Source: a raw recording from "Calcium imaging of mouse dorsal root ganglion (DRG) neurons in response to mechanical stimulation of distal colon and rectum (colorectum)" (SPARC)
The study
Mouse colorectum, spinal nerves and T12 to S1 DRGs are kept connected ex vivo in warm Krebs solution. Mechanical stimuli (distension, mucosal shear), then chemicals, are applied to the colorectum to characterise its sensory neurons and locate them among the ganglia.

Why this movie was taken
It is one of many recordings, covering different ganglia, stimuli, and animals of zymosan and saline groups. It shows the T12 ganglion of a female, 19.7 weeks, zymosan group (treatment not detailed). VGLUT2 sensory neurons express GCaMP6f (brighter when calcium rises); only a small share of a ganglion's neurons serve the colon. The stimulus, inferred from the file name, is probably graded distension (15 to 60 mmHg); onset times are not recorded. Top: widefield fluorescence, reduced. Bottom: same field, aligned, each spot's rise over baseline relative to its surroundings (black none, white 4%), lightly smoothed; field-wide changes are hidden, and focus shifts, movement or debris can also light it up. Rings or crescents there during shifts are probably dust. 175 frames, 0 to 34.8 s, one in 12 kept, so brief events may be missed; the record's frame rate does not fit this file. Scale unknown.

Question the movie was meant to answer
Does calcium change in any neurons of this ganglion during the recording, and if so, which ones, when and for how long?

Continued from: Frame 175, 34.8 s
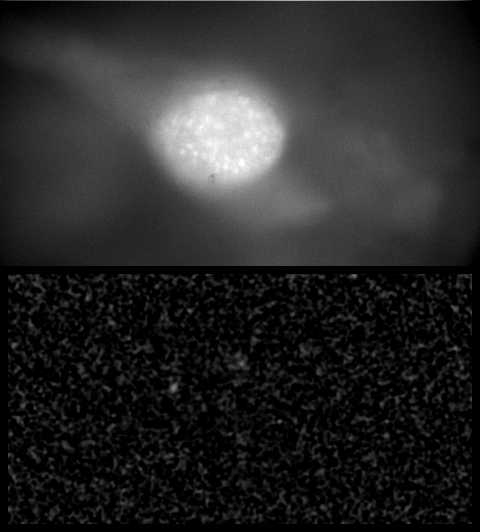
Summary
The T12 ganglion stayed mostly quiet, with about five scattered sites where sensory neurons probably raised calcium. In these cells, spikes from a peripheral ending can invade the soma, open voltage-gated calcium channels and brighten GCaMP6f, until pumps, exchangers and mitochondria clear the ion.

The most repeatable is a recurrent cell toward the shorter nerve stump. It gave about ten brief transients at one place, near 7.0, 9.6, 10.4, 15.6, 19.0, 22.4, 26.4, 30.8, 32.0 and 33.8 s. A close neighbour fired one longer burst, from about 27.6 to 31 s with its peak near 29.0 s. An interior soma rose from about 19 to 22.6 s and again from 25.0 to 27.8 s. A margin core peaked near 31.0 and 33.0 s beside a broad halo that began by 24 s.

The site near the longer nerve was weakly raised at the start, in bouts until about 8 to 10 s, then clearly from 30.4 s to the end. The patch at 22.8 to 24.4 s lies about two soma widths away and is a different, doubtful site.

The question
Yes for several cells, though not for the cause. The recurrent cell, its neighbour (peak rise about 4 to 8%, depending on how it is averaged), the interior soma and the margin core (30.2 s to the end) are the best supported. The longer-nerve site (30.4 s onward, unfinished) is likely but less certain early on. The halo, the early margin spot and the 12.8 s patches are doubtful, and the streak at the margin is probably debris or an edge.

The field dimmed by about 4% outside the ganglion and 1% inside it around 33 s, and the ganglion jumped slightly sideways near 25.0 and 29.6 s; the main transients do not follow these steps, except that the margin's second peak coincides with the dimming. Without a stimulus time, the movie cannot say whether distension caused any of them. The clock is uncertain too: at the 100 frames per second used in a published version of this preparation (PMC6513768), 2100 frames would last 21 s, close to four 5 s pressure steps, so all durations may be overstated.

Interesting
1. The recurrent cell fires at irregular intervals of about 1 to 5 s. The same spot also flickers briefly in two other recordings of this ganglion, one of them under mucosal shear, so ongoing firing is likelier than a response to distension. Confidence is moderate to high that it is one neuron, moderate that the firing is spontaneous. Recording without stimulation, then with lidocaine on the peripheral nerve, which silenced most spontaneous transients in inflamed mice in other work (PMC11017743), would test where the spikes arise.

2. The longer-nerve site rises late and stays up here and in a second probable distension recording of this ganglion, but shows no late rise in the shear recording. A stretch-sensitive afferent recruited at the higher pressures would do this. Confidence is low to moderate, because three recordings without stimulus times are few and slow drift could contribute. A pressure trace on the same clock, with repeated steps, would test it.

3. The recurrent cell and its neighbour lie about two-thirds of a soma's width apart and were raised together only around 30.8 s, which favours two overlapping neurons firing mostly independently. Colonic inflammation increases gap-junction coupling among satellite glia in mice (PMC4602093), but their separate timing gives no sign of coupling here. Confocal imaging, with a gap junction blocker, would separate the cells and test it.

